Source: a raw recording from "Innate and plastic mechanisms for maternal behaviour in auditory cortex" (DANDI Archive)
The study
Pups away from the nest emit ultrasonic distress calls, and virgin females can learn to retrieve them while housed with a mother and litter. The authors imaged calcium in excitatory or inhibitory neurons of auditory cortex in female mice during tones, pup calls and tempo-morphed calls. 'Prototypical' calls have the most common interval between syllables.

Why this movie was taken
It is one of many recordings made at successive stages (naive, first retrieval, 24 and 48 h later). Mouse NV36 (C57BL/6), a co-housed virgin tested for retrieval every 12 h, had just begun to retrieve. Two-photon imaging in vivo of a calcium indicator (not named) in excitatory neurons; a cell brightens as calcium rises with firing. The file's label lists one prototypical call (j8a) and two non-prototypical calls (j1a, j3a); sound times are not stored. One grey panel, 3.9 frames per s, 59.14 s, cut from raw frames 223-456 of 1220. Running mean of 3 frames (0.8 s), slight spatial smoothing, fixed contrast, enlarged 1.5-fold; no motion or bleaching correction. The authors note mirror alignment problems. Scale not recorded; the view may be rotated or mirrored.

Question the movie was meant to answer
How do excitatory neurons in auditory cortex respond to prototypical and non-prototypical pup calls at this stage of maternal experience?

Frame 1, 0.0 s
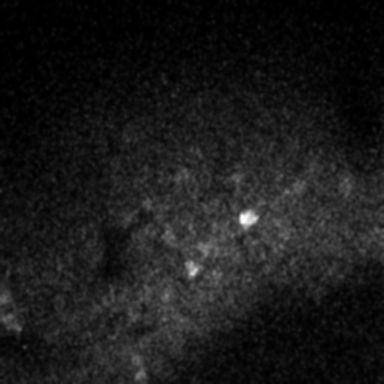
The tissue is auditory cortex in a living female mouse, where excitatory neurons, mostly pyramidal cells, receive sound-driven input from the thalamus and from one another, while local inhibitory cells (not reported here) restrain them. When an excitatory neuron fires, calcium enters through voltage-gated channels and binds the indicator; the signal outlasts the spikes, so brightness reports recent firing rather than single spikes. In work on other mothers and co-housed virgins, maternal experience, helped by oxytocin, shifts the balance of excitation and inhibition and strengthens cortical responses to pup calls. This virgin has just begun to retrieve, so the recording asks whether her neurons respond only to calls with the common syllable interval or also to faster or slower versions.

At this moment activity looks sparse. Two compact cell bodies stand far above the surrounding mesh of dendrites and axons, the brighter one most strongly, while a few neighbours are only faintly visible. The bright pair may be firing, or may simply carry much indicator or high resting calcium; one frame cannot tell. The dark gap beside the labelled tissue is probably a blood vessel, whereas the dim outer field may reflect poor illumination, so silence there cannot be read as inactivity.

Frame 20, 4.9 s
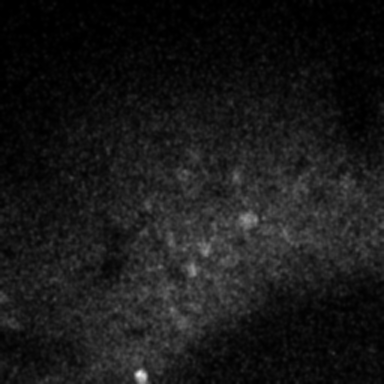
The two bright neurons are probably coming down from an earlier burst of firing, which answers the question left open in the first note: much of their brightness was a calcium signal, not just a heavy load of indicator. The brighter soma loses about 40% of its signal in the first 1.5 s, holds nearly level until about 4 s, then falls again, all without changing place or outline. Pumps and exchangers clear calcium and the indicator releases it, and the pause suggests that some spiking continued part-way. Its partner also dims, and so does the labelled patch at the tissue's far edge.

Meanwhile another compact cell near the lower edge of the labelled band brightens in two steps from about 2.3 s, peaks near 4.1 s and has lost about a quarter of its signal by 4.9 s. Activity has thus passed to a different neuron rather than rising across the population. A tiny spot that lights up between 3.1 and 4.6 s may be a bouton or dendritic segment. Without sound times, none of these changes can be tied to a call.

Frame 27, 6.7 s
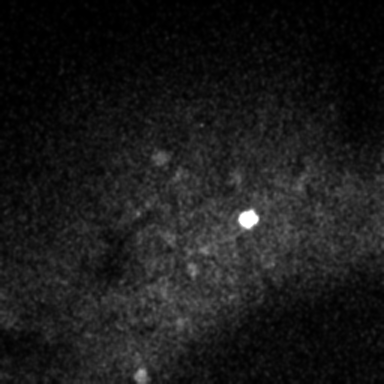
The neuron that had been fading since the start fires again, this time hard. Its cell body reaches its lowest level near 5.6 s, then climbs within about half a second until it exceeds the display range, so the true peak is hidden. This fast rise after a five-second decline fits a burst of spikes loading calcium faster than pumps can clear it. Just before the surge its soma shows a darker interior, probably indicator-filled cytoplasm around a dimmer nucleus. A faint process, probably a dendrite, also becomes visible beside it.

A second neuron, well separated on the side away from the tissue edge, rises weakly at almost the same moment, from 6.1 to 6.7 s. The tissue hardly shifts and other faint cells do not change with it, so this is probably a real, smaller calcium transient, and the two cells may share an input. Recruitment stays selective: most neighbours hold steady and the lower-edge cell is dimmer than at its peak. A sound could drive the pair; spontaneous activity is equally possible.

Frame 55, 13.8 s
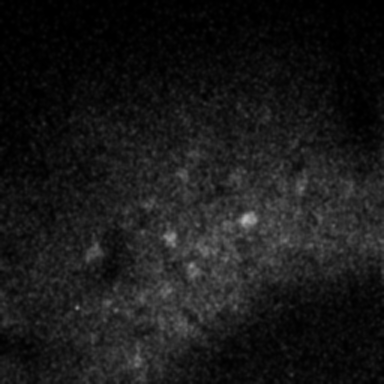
The strongly active neuron probably keeps firing for several seconds before it recovers. The core of its soma stays beyond the display range until about 10.5 s, the clipped part shrinking slowly, and only then dims to a moderate glow by 13.8 s. The weaker cell that rose with it loses half its signal in under a second and is almost gone by 9.0 s. Clearance alone can therefore be quick in this tissue, and such a long plateau suggests continued spiking, although a very large hidden calcium load could also clear slowly. The faint process beside the soma is lost by about 7.9 s. Thin dendrites clear calcium faster because they have more membrane per volume, though a focal shift could also hide it.

The lower-edge cell sinks over several seconds. Late in the interval, other neurons take over: one between the bright cell and the vessel-like gap strengthens from 12.5 s, and one across the gap emerges by 13.8 s. Their modest, nearly coincident rises could reflect shared input, but spontaneous firing or slight focal drift remains possible.

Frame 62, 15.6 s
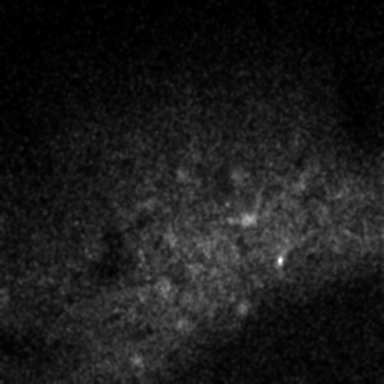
A compact structure near the tissue edge lights up while the modest activity beside the vessel-like gap dies away. The structure appears by 14.5 s and strengthens for about a second to 15.6 s, with a thin process leading away. It is much smaller than the nearby somata, so it is probably a dendritic segment or a bouton with local calcium entry; the tip of a cell entering focus is the alternative.

The neuron beside the gap loses about a third of its signal between 14.0 and 14.8 s, and the one across it fades as well, a speed that calcium clearance can explain. The previously bursting soma stops declining, brightens slightly and shows processes on two sides, probably its dendrites, as a few new spikes or a slightly different plane would both produce.

Faint cell bodies also emerge near the tissue edge, which suggests a small change of depth. The tissue shifts sideways by only about a tenth of a soma width and the vessel-like gap keeps its contrast, so a large slip of the plane is not shown.

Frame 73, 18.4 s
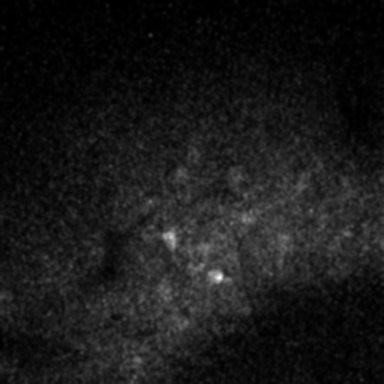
The network's visible activity shifts to two other excitatory neurons. A neuron beside the vessel-like gap, probably the one seen near 12.5 s, creeps up from about 16.3 s, and its tapering outline suggests a pyramidal cell body. At 17.1-17.3 s it steps up sharply, at the same moment that a second neuron, nearer the tissue edge, begins a steep rise from near background to a peak at 17.9 s. The second cell then eases, while the first keeps climbing until about 18.6 s. Such a joint onset in cells that hold their places fits spike bursts driven by shared input. A call could provide it, but so could spontaneous network activity.

The compact structure near the tissue edge fades over about a second and a half, as a brief local calcium transient would. The formerly bursting soma loses its processes and dims to a faint patch by 18.4 s. Calcium clearance could explain the dimming; losing processes and nearby faint cell bodies together suggests a slight change of depth as well.

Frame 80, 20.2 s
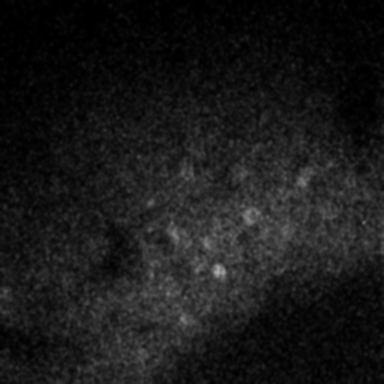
The tissue now slides sideways under the microscope, by about a third of a soma width between 18.9 and 20.2 s, and the depth probably changes with it. Several cells therefore change shape because their somata are cut at new levels, more than because they fire. The pyramidal-looking neuron beside the vessel-like gap loses more than half its signal in about a second and shrinks to a faint, slanted streak, a drop to which clearance and defocus may both contribute. The flattened patch left by the first bursting neuron opens into a round soma with a clear ring by 19.7 s. The dark centre is probably the nucleus, with the indicator filling the surrounding cytoplasm. Its brightness hardly rises, so a strong burst is unlikely.

The neuron nearer the tissue edge stays the brightest and dims only gradually, losing its side process and becoming rounder. Its steep rise at 17.1-17.9 s came before this movement and its signal outlasts it, so that rise remains good evidence of firing. A fine process visible at 19.5-19.7 s fades by 20.2 s, again fitting movement.

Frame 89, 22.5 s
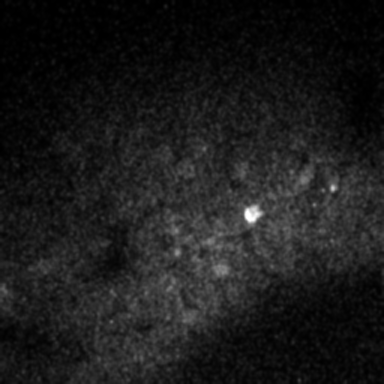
The ring-shaped neuron, which sits where the first burster did and is probably the same cell, now fires a strong burst, the clearest calcium rise since 6.7 s. Its soma fills in and nearly doubles its modest signal by about 21.2 s, holds, then climbs steeply from 22.0 s and exceeds the display range by 22.5 s. That suggests a few spikes first, then firing fast enough for calcium entry to outpace clearance. The dim nuclear centre disappears early, so a shift to a plane grazing the soma may explain part of the first phase. A thin dark channel, probably a capillary, sharpens beside the cell and also points to a depth change, as the tissue is still sliding slowly sideways. Movement alone hardly explains the later surge in one soma while its neighbours stay steady or dim.

The neuron nearer the tissue edge keeps fading, consistent with clearance or defocus. A tiny spot, perhaps a bouton or dendritic segment, lights up by 21.5 s and is nearly gone by 22.5 s; another emerges farther along the band from 22.0 s. With recruitment this selective, a call response and spontaneous firing remain equally possible.

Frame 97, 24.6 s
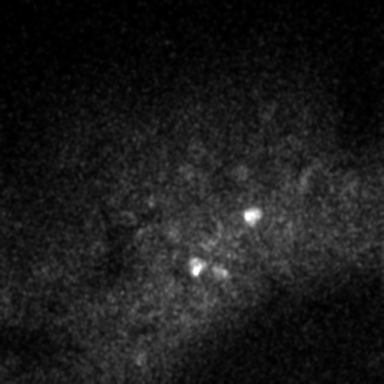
Activity spreads to a second excitatory neuron while the first one's burst is still being cleared. This cell near the tissue edge lies where the first burster's initial partner was and is probably the same neuron. Hardly distinguishable at 22.5 s, it emerges patchily by 23.3 s and climbs to a strong signal by 24.3-24.6 s, probably from a run of spikes. The neuron beside it, active since 17.3 s and fading, roughly doubles its signal between 23.5 and 24.5 s, mainly on one side. The pair could share an input or be connected, but such lopsided brightening also fits a new section through the soma.

The earlier burster stays near or above the display limit for about two seconds and only begins to ease by 24.6 s, so continued spiking, slow clearance or both may sustain it. Its surge leads the second neuron's by over a second, which argues against one brief common trigger, though a multi-syllable call could recruit cells at different times.

Depth still drifts: the probable capillary vanishes by 23.3 s, and an elongated cell farther along the band thins to a streak. The tiny spot also fades by 23.6 s.

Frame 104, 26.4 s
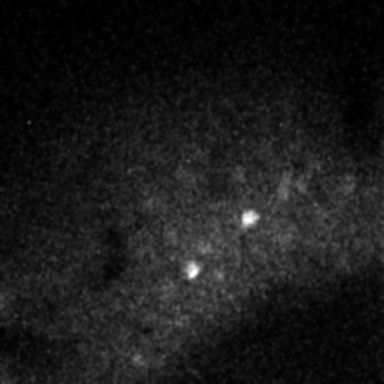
The two recently active neurons still hold high calcium, and the first burster probably adds a few more spikes before clearance takes over. Its soma refills to a uniform glow beyond the display range by 25.1 s, then dims and becomes patchy by 26.4 s. The easing at 24.6 s was therefore not yet a sustained decline. The second neuron, nearer the tissue edge, dims only slightly over almost two seconds, so continued spiking or slow indicator release probably sustains it.

Its neighbour fades nearly into the background by 26.4 s, losing half of its rise in under a second. The weakly active cell at 6.7 s cleared just as fast, so a short burst remains possible; a brief change of section is the alternative, because the tissue is drifting. The two cells may thus have fired together, then parted as only one kept spiking.

Depth does change: between the two active cells, a dim ring-shaped soma with a dark, probably nuclear, centre appears at 25.6-25.9 s and is lost by 26.4 s, while the elongated cell farther along the band gives way to other faint structures. None of these suggests new recruitment, so activity remains sparse.

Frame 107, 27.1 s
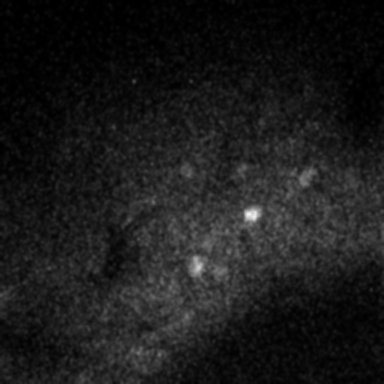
Both active neurons remain calcium-loaded while the brain makes a quick movement, so this interval shows no convincing new firing. Within about half a second the tissue jumps sideways by roughly a third of a soma width, carrying both cells the same way. A depth change probably goes with it.

The neuron nearer the tissue edge loses about a third of its signal between 26.4 and 27.1 s and becomes a broader, patchier soma. After almost two seconds of near-steady signal this could be the start of real clearance, but averaging across the jump blurs the cell and a different section through it may add to the drop.

The first burster dims little. Its soma looks stretched into a tapered shape at 26.9 s and is compact again by 27.1 s, too quick for a cell to remodel and as expected when frames before and after the jump are blended. At the same time, faint cell bodies sharpen farther along the band and away from the tissue edge. Such weak, scattered, simultaneous changes fit movement better than a shared call response, although small calcium rises cannot be excluded.

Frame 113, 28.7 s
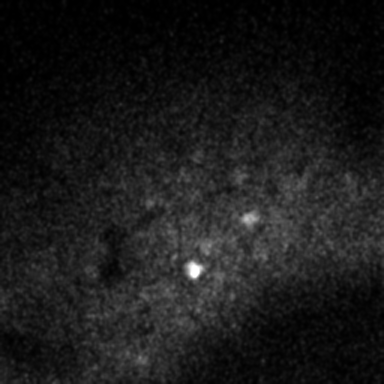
The neuron nearer the tissue edge probably fires again while the first burster finally clears its calcium. The edge neuron's patchy soma narrows into a triangle by 27.4-27.6 s, and by 27.9 s a thin process, probably a dendrite or the start of an axon, leads from its tip toward the tissue edge. The soma then brightens from 28.2 s, fills in and exceeds the display range by 28.7 s. A fresh run of spikes would explain this quick rise.

Refocusing may contribute: the process vanishes, a thin dark line like the probable capillary seen earlier appears beside the cell, and a faint soma emerges between the two active neurons. The drop at 26.6-27.1 s, which I suggested might begin real clearance, was therefore probably largely a change of section.

The first burster dims steadily throughout, keeping its outline until about 28.4 s, which fits clearance without much new spiking. Because the two neurons move in opposite directions, a common drive to both now looks unlikely.

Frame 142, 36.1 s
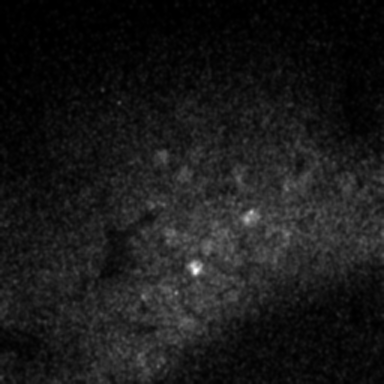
The neuron nearer the tissue edge sustains its high-calcium state and then slowly recovers. Its signal peaks near 30 s, and part of its soma stays beyond the display range until about 35 s while the clipped area shrinks; it is patchy by 36.1 s. This long plateau supports continued spiking over a brief focal change.

The first burster finishes clearing by about 30 s and then produces two smaller calcium rises. Its signal roughly doubles to a peak near 31.5 s, and does so again from 34.4 to 35.2 s. The second time, the neuron away from the tissue edge rises with it from near background and then fades over two seconds. These two cells also rose together at 6.1 s, so a shared input is becoming more likely.

A tiny spot farther along the band, probably a bouton or dendritic segment, flashes near 31 s. Across the vessel-like gap, another neuron climbs from 31.6 to 32.4 s and loses half its rise in about a second, a plausible brief calcium transient. No population-wide response appears, but a small group could be answering a call.

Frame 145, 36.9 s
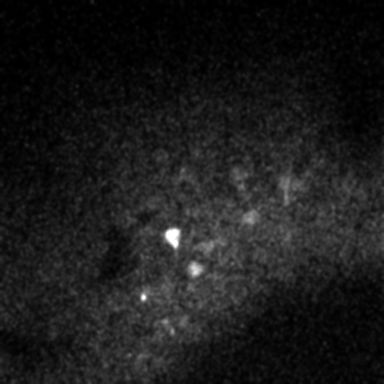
The pyramidal-looking neuron beside the vessel-like gap, probably the cell seen near 16.9 s, now probably fires a strong burst. Its soma is barely distinguishable at 36.1 s, becomes distinct by 36.6 s and exceeds the display range by 36.9 s, with a short process, probably a dendrite or the start of an axon, at its tapered end. Frame averaging spreads the onset, so the underlying calcium entry may have been even more abrupt.

A small, compact structure lower in the labelled band brightens over the same half second. It could be a bouton or dendritic segment of this neuron or of another cell driven by the same input; no connection is visible.

A vertical process becoming clearer farther along the band, and changes in the gap, suggest the plane is shifting too, but focus alone hardly explains such a large rise. The two previously active neurons dim, so recruitment remains selective. A call could have triggered it, but so could spontaneous activity.

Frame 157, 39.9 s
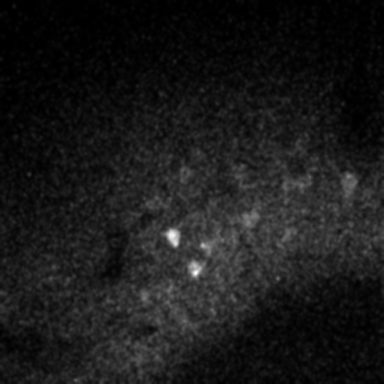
The pyramidal-looking neuron beside the vessel-like gap passes the peak of its burst and begins to clear its calcium. The clipped area of its soma is largest near 37.4 s and shrinks steadily, but its core stays beyond the display range until about 39.7 s, almost three seconds in all; internal contrast shows by 39.9 s. The persistence of its tapered outline favours clearance over defocus, with residual spikes possible. Its faint process disappears late in the decline.

The small, compact structure that lit up with this cell stays bright to 37.9 s but is nearly gone by 38.9 s, while the soma is still clipped. A bouton or dendritic segment should clear calcium faster because it has more membrane per volume, although such a small target is also easily lost by a focal shift. Their shared onset still does not prove a connection.

The nearby neuron on the tissue-edge side stays moderately bright and patchy. At the band's far end a faint soma rises modestly from about 39.2 s, perhaps from a few spikes, and a small spot emerges between the two nearer cells. No other strong burst follows.

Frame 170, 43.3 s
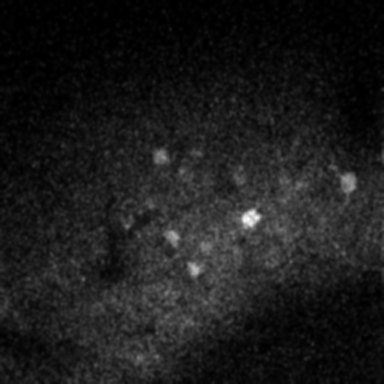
Three separated excitatory neurons brighten almost together, the best candidate so far for shared input. One is the first burster, faint until 42.6 s, which exceeds the display range by 43.3 s, probably from a burst of spikes. In the same quarter of a second the cell away from the tissue edge emerges from near background and the neuron at the band's far end begins a rise that more than triples its signal. The tissue hardly moves, and widely spaced cells change while others between them do not, so focal drift is an unlikely cause.

The first burster and the cell away from the tissue edge also rose together at 6.1 and 34.7 s. This repeated pairing makes a common input, or one cell helping to drive the other, more plausible than chance. A pup call could recruit such a group, but so could spontaneous network activity.

The pyramidal-looking neuron beside the vessel-like gap keeps dimming over more than three seconds, consistent with slow clearance; its neighbour nearer the tissue edge dims less. A tiny spot farther along the band flashes near 41 s at the site that lit up near 31 s, so it is probably one bouton or dendritic segment with recurring calcium entry.

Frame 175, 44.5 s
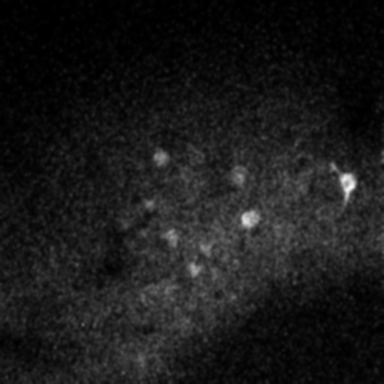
The neuron at the band's far end now fires more strongly, while the first burster begins to clear its calcium. The far-end soma rose with the others at 42.8-43.3 s, holds until about 43.7 s, then steps up again by more than half to a peak near 44.5 s, mostly in a cytoplasmic ring around a dark centre, probably the nucleus, from which the indicator is largely excluded. Two processes at opposite ends, probably dendrites, brighten with it, so calcium is probably rising beyond the soma. The tissue is almost still at this moment, so a passing change of section is a weaker explanation.

The first burster dims steadily after about 43.5 s but keeps its rounded outline, which fits clearance, and the cell away from the tissue edge declines in parallel. Another faint ring-shaped soma brightens with the far-end cell's second step, perhaps from a few spikes of its own.

The second step does not weaken the case for a common trigger at 43 s, because the far-end cell took part in that first event. A multi-syllable call could produce both steps; so could continued spontaneous firing.

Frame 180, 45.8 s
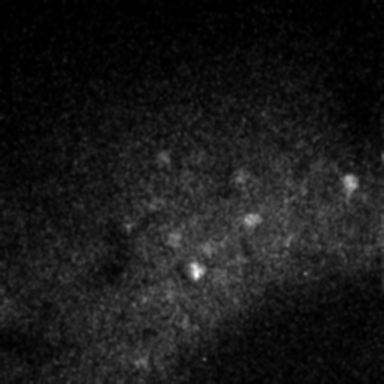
The neuron nearer the tissue edge probably fires again while the cells active around 43-44 s lose signal. Its V-shaped soma begins to brighten at about 44.7 s, becomes strongly bright by 45.3 s and holds through 45.8 s, as expected when a short run of spikes loads calcium faster than pumps remove it. The rise starts before a small sideways shift of the tissue that peaks at 45.8 s, so movement may alter its outline but hardly causes it.

The far-end neuron loses half of its rise in a little over a second, the same speed at which the first burster and the cell away from the tissue edge fade after their joint event. Ordinary clearance therefore explains most of its decline. Its processes fade and its dark, probably nuclear, centre blurs as the signal falls, to which the small shift may add.

A tiny spot near the tissue edge from 45.6 s could be a bouton or a process entering focus. Recruitment stays selective, and a call response remains unproven.

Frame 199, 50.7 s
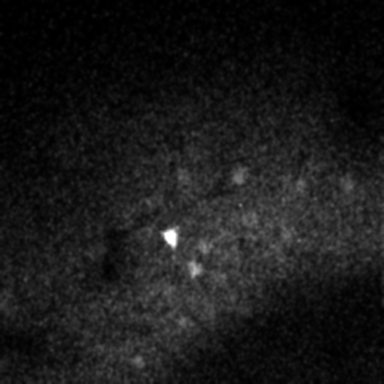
The pyramidal-looking neuron beside the vessel-like gap probably fires a second strong burst, about 14 s after the one near 36.9 s. Its soma stays faint to moderate through 49.9 s, with small ups and downs, then exceeds the display range by 50.7 s, its triangular outline sharp. This cell can evidently be driven hard repeatedly. Over the same half second a fainter neuron away from the tissue edge, not the one active at 43.3 s, roughly doubles its weak signal, so the two may share an input. A call could do that, but so could spontaneous firing.

Earlier, the neuron beside the edge neuron, last active at 17.3-25 s, rises from 45.8 to 46.4 s and loses half its rise in about two seconds. A soma at the labelled patch on the tissue's far side rises and falls with it. The tissue has settled back by then, so both are probably real, brief transients.

The rest of the network recovers. The edge neuron dims gradually, the first burster sinks almost to background, and the far-end cell fades over several seconds, as calcium clearance would produce. Recruitment remains selective.

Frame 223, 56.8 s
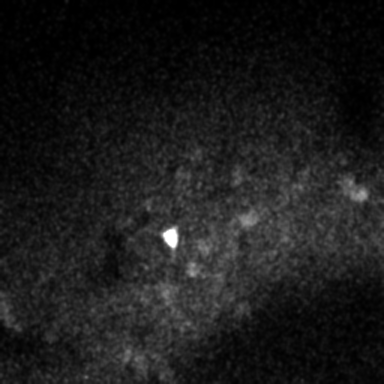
The pyramidal-looking neuron beside the vessel-like gap probably keeps firing after its second burst, because its soma stays beyond the display range for the full six seconds. After the burst near 36.9 s its core returned to range in just under three seconds. The clipped area also shrinks by about half until 53 s and then grows again, exceeding its first size by 56.8 s, as fresh spikes refilling calcium would produce. Its lower process, probably a dendrite or axon start, shows at 51.7 s, is lost at 52.7 s and returns faintly, as expected from drift over a steadily bright soma.

Other changes are modest and staggered. The far-end neuron roughly doubles between 51.2 and 52.0 s and fades again by about 54.5 s; a second cell body against it rises steeply from 56.0 s. The first burster, midway along the band, more than doubles from 53.0 to 54.0 s and then falls slowly. A section through its nucleus may shape its ring, but the rise is probably a further run of spikes. The edge neuron fades slowly, consistent with clearance. One neuron thus dominates, with no sign of a shared response.

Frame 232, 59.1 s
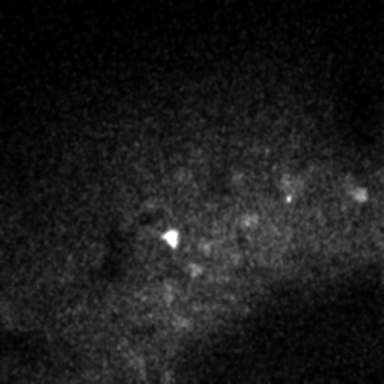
The pyramidal-looking neuron beside the vessel-like gap keeps its calcium very high, now for more than eight seconds after its second burst, and the movie ends before its core returns to range. The clipped area of its soma shrinks by about a third in the last second, so a decline may just be starting. Continued spiking explains the long plateau better than slow clearance of one load. Its tapered outline rounds by 58.4 s and then becomes pointed on one side as its lower process disappears, probably because the plane cuts the soma differently.

At the band's far end, the second cell body that rose at 56.0 s dips, then strengthens again by about 58 s and stays bright, while the far-end neuron beside it fades. Two neighbouring neurons can thus be active at different times.

Farther along the band, a tiny spot appears by 57.7 s and stays bright to the end beside a faint soma. It lies where spots flashed near 31 and 41 s, so it is probably one bouton or dendritic segment with recurring calcium entry.

Activity thus stays sparse and mostly staggered to the end. Without sound times, this stretch cannot show whether these neurons prefer prototypical calls.

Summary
In auditory cortex, excitatory neurons integrate thalamic and local input under inhibitory restraint. Spikes admit calcium, which pumps and exchangers then clear; brief transients here lose half their height in about 1-2 s, so plateaus of several seconds suggest continued firing. Activity stays sparse: a few neurons fire strongly in turn while most visible somata stay dim.

The first bright neuron declines from 0 s, then bursts at 6.1-6.7, 22.0-22.5 and 42.8-43.3 s, with smaller rises near 31.5, 35 and 54 s. Its initial partner is the tissue-edge neuron that rises at 23.3-24.6, 28.2-28.7 and 44.7-45.3 s. A neighbour of the edge neuron rises at 17.1-17.9 s, together with the pyramidal-looking neuron beside the vessel-like gap, and again near 46 s.

The pyramidal-looking neuron bursts near 36.9 s, and again by 50.7 s, staying high until the end. The clearest shared event is at 42.8-43.3 s, when the first burster, a cell away from the tissue edge and the far-end neuron rise together. The first two also rise together at 6.1 and 34.7 s. The tissue moves sideways mainly at 19-23 and 27 s; weak changes then, and small depth changes at any time, are uncertain.

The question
The movie does not answer it. It shows that a few excitatory neurons at this stage produce strong, repeated calcium rises (6.7, 22.5, 28.7, 36.9, 43.3 and 50.7 s), a necessary basis for measuring responses. At 43 s three cells begin to brighten together while the tissue is nearly still, the best candidate for a shared call response, but spontaneous activity fits too.

Without sound times, no rise can be assigned to a prototypical or non-prototypical call, so neither responsiveness nor preference can be judged. Movement and the display limit also hide weak responses and true peaks. One short stretch, with no earlier stage for comparison, cannot show an effect of maternal experience.

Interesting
1. The first burster and the cell away from the tissue edge rise together three times (6.1, 34.7 and 43 s), more tightly than time-shifted traces predict. In another recording of the same mouse and field at this stage, the second cell also rose with both large rises of the first, though it rose alone four times. Shared input is likely, at moderate confidence; a direct connection is a guess. The tissue-edge neuron follows the first burster by about two seconds twice (22 then 24 s; 43 then 45 s) but not after 6.1 s, so that order is weak evidence. Sound times over all 1220 frames would test whether calls recruit the pair.

2. The pyramidal-looking neuron leaves the display limit within three seconds of its first burst but stays beyond it for over eight seconds after its second, its clipped area shrinking and then growing again. Prolonged, renewed firing is likely, at moderate confidence; cell stress is possible. Unclipped traces and targeted electrical recording would separate these.

3. At 27.1 s the two active neurons are displaced together, by about a third of a soma width in half a second. Shared tissue movement is very likely; a link to the mouse's movement or arousal is a guess. Motion-corrected volumetric imaging with a calcium-insensitive marker, plus video of body and pupil, could test whether movement also accompanies real firing.

